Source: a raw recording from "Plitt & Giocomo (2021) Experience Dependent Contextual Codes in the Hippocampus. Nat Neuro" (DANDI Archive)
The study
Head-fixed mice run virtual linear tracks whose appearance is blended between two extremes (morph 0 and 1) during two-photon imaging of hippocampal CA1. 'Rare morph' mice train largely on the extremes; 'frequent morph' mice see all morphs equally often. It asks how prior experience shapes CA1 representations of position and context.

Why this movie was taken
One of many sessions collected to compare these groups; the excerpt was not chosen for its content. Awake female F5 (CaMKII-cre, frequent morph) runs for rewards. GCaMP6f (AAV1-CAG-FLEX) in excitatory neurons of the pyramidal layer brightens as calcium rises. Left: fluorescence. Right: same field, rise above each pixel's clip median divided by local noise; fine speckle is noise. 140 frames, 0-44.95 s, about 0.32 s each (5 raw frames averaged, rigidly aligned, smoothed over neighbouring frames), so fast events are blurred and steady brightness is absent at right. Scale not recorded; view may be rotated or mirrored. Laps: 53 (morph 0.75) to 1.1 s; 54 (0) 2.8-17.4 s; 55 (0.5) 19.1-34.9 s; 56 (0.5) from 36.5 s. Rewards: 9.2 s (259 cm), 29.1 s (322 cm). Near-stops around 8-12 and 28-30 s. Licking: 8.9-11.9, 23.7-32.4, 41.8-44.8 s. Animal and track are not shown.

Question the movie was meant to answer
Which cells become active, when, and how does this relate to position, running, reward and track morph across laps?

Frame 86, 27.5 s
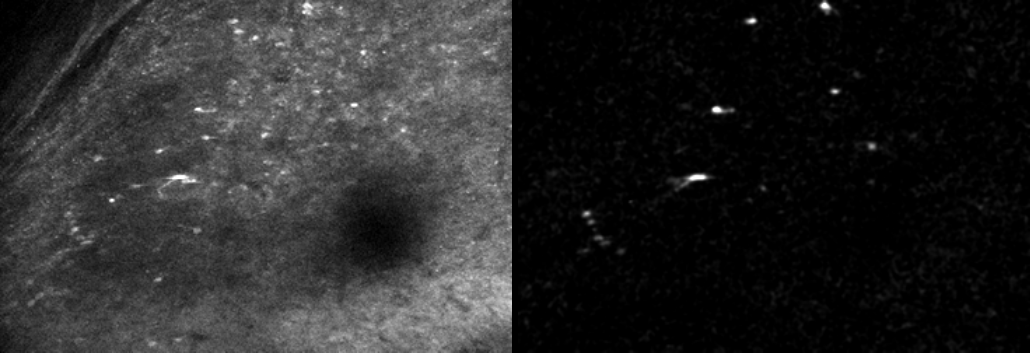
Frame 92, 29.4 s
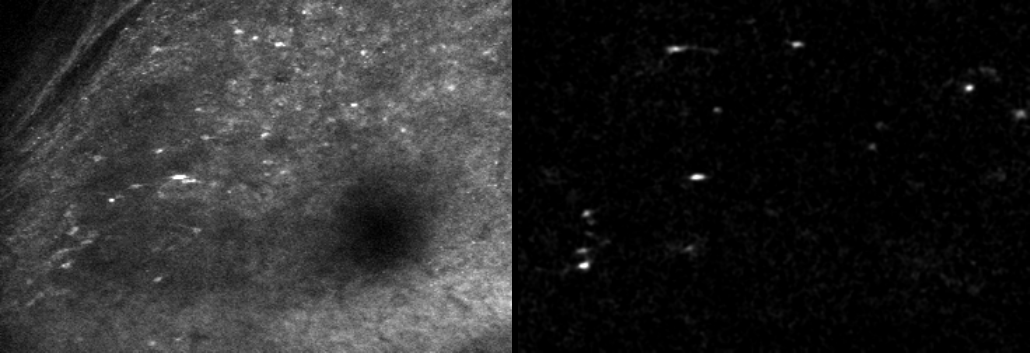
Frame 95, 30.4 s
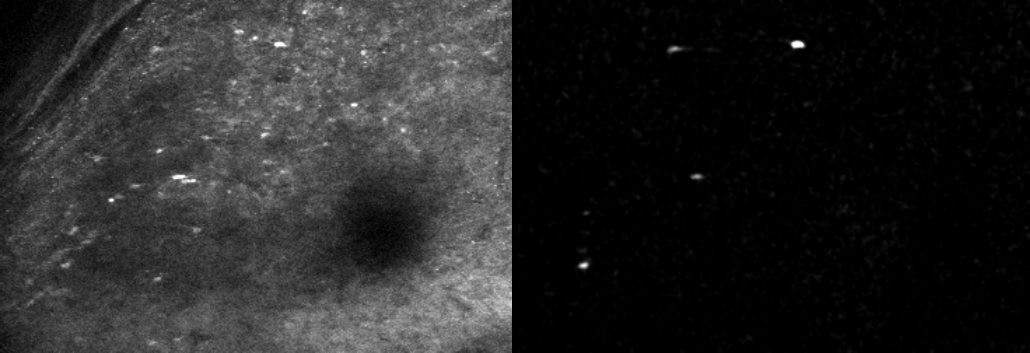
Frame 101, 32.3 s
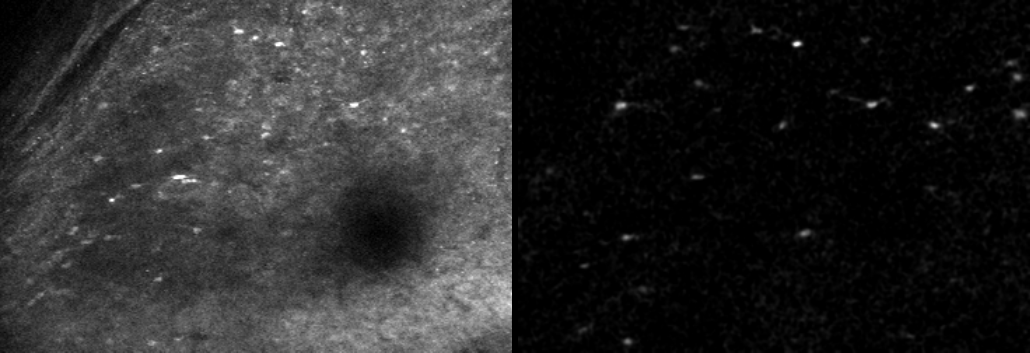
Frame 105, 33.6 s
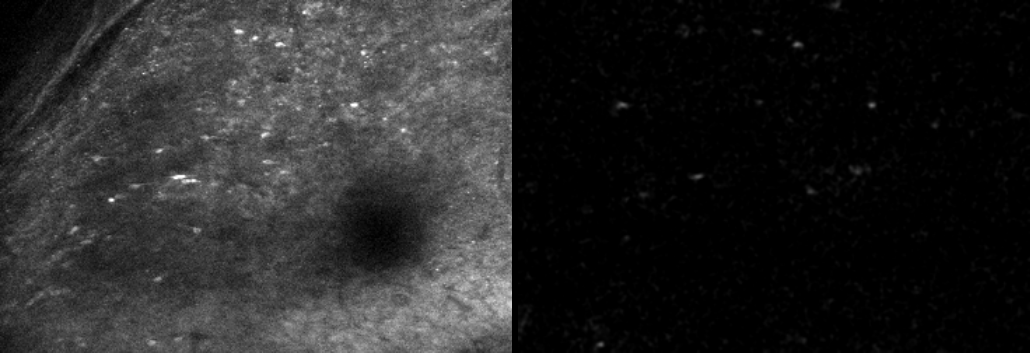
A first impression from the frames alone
Lick-onset sequence repeats in laps 55 and 56, extended by two more cells at nearly the same delay. Seen: the notes pair two cells (double-burst neuron and compact soma) across the two lick bouts. The contact sheets suggest two more. The branching cluster neuron, lit at 25.5 s, is lit weakly at the same site at 43.7 s (1.8 and 1.9 s after lick onset). A chain soma, lit at 26.8 s, is lit at 45.0 s (3.1 and 3.2 s after lick onset). Neighbours active beside them in lap 55 are missing in lap 56, so this is not one shared glow. Inference: an internally timed sequence started by licking or reward expectation, since the notes place the first peaks at different positions (about 250 and 287 cm). A shared morph-0.5 place sequence with a small shift is the main alternative.

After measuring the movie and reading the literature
Reward-approach cells repeat, but licking does not start them
On two runs through the same blended virtual track, the same four hippocampal cells lit up as the mouse slowed and licked, later than track position alone would predict; one of them had already peaked before licking was recorded, so licking cannot have started the sequence, and two runs cannot say what did.

Two tests decide the claim. One cannot be run: alignment to lick, speed, position and reward over all morph-0.5 laps. The other, the population match without the four named cells, came out unresolved. The conclusions are therefore narrow.

The repeat itself is real. Four of four named sites light in laps 55 and 56 at matching coordinates, while both lap-55 neighbours that I measured stay dark in lap 56. Glow and drift do not explain that.

The proposed cause fails. The double-burst cell starts rising at 22.6 s and reaches its first peak by 23.6 s, before the recorded lick bout at 23.7 s; in lap 56 it rises after licking begins. Onset order changes. The chain cell peaks at 2.5 s in one lap and 3.2 s or later in the other. In the morph-0 lap the mouse slowed and licked with almost no response from the four. Unlisted single licks remain possible.

What is left is a timing shift. All four cells come later than position predicts, by 1.9 s on average. An unselected search returns five sites, the four plus one at (339,74), which is a tie or fits position. Late in lap 56 the 153-site population matches better at the lick lag (0.22) than at equal position (0.07; difference CI 0.06 to 0.24), but lap start reaches 0.18, and slowing coincides with licking. Without the four cells the difference CI includes zero, the best match is below the shuffle 95% level, and the number of sites active in both bouts is at chance.

Earlier in the lap position also fits worst (0.22 against 0.28 and 0.27). This goes against my earlier reading that a place sequence switches near the reward.

Other movies do not repeat the approach effect (0 of 3). In R3 the early lap fits position (0.32 against 0.24 for lick), the approach is unresolved, and after reward the match is to reward (0.20 against 0.01 for position). F5 shows a weak post-reward match (0.10 against -0.10). R1 is uninformative.

Processing: five-frame averaging and 1-2-1 smoothing blur onsets by about a frame or two, so onset-order differences of 0.3 s are soft; A's first peak before licking and the 1.9 s shift are larger. Positions come every 2 s, but linear and smooth interpolation agree. The excerpt cuts off the chain cell's peak and lap 56's reward, and two laps allow chance.

Reward-relative CA1 sequences (PMC12229899, opened) and lick and slowing coding (PMC11015045, opened) are known. The source paper could not be read. I favour approach-related firing at about 55%, cause untested.

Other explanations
(1) Place cells with ordinary lap-to-lap field variability, about 22%. For: two laps, five cells, H fits position by cross-correlation. Against: half-rise shifts of 26-71 cm, 4 of 4 in one direction. Test needed: position variance over many laps; cannot be run here.
(2) Time since lap start, elapsed time or running speed, about 20%. For: lap start is nearly as good as lick late in the lap, and equal to it earlier (lick minus lap start CI -0.05 to 0.07). Against: in lap 54 the mouse slowed (9 then 0 cm/s) without recruiting A-D, but that lap has another morph.
(3) Lick-triggered internally timed sequence, as first proposed, about 2%. Against: A peaked before the lick bout, order changed, D's and H's delays differ, and 0 of 4 cells were recruited strongly in the lap-54 bout. Caveat: isolated licks outside the listed bouts are not recorded here.
(4) Artefact, about 1% for the repeat: sites agree to a few pixels and neighbours differ.

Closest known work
Nearest, opened: PMC12229899 (Sosa, Plitt & Giocomo 2025). Same: CA1 cells on a 450 cm virtual track that follow reward rather than place, in sequences, with licking and speed separated by a GLM and omission trials. Differs: hidden reward zones moved in blocks there; here a shift between two laps of one nominal morph. Left as new: at most that one-lap shift, in 4 cells.
PMC11015045 (opened): hippocampal cells coding space, low velocity and appetitive licking together; 24% modulated around appetitive lick onset. Same: firing tied to slowing and licking. Differs: no lap-sequence alignment.
PMC9076532 (opened): place codes gated by engagement; related, different test.
PMC7023678 (Gauthier & Tank 2018): tried, not available; known here only as a citation in PMC12229899.

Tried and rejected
Withdrawn from my first report: 'cells before licking fit position, then the sequence switches'. Five chosen early cells fit position (rms 0.39), lap start (0.47) and lick (0.48) almost equally, and the population fits position worst.
Withdrawn: the other movies as repeats of this finding; they show post-reward alignment.
Lap 54 as lick control: only partly valid, since its morph differs. Same cells in the other F5 movie: different field. R1: every alignment r below 0, uninformative. F5 before reward: r near 0, uninformative. Full-rate traces over all laps: not available.

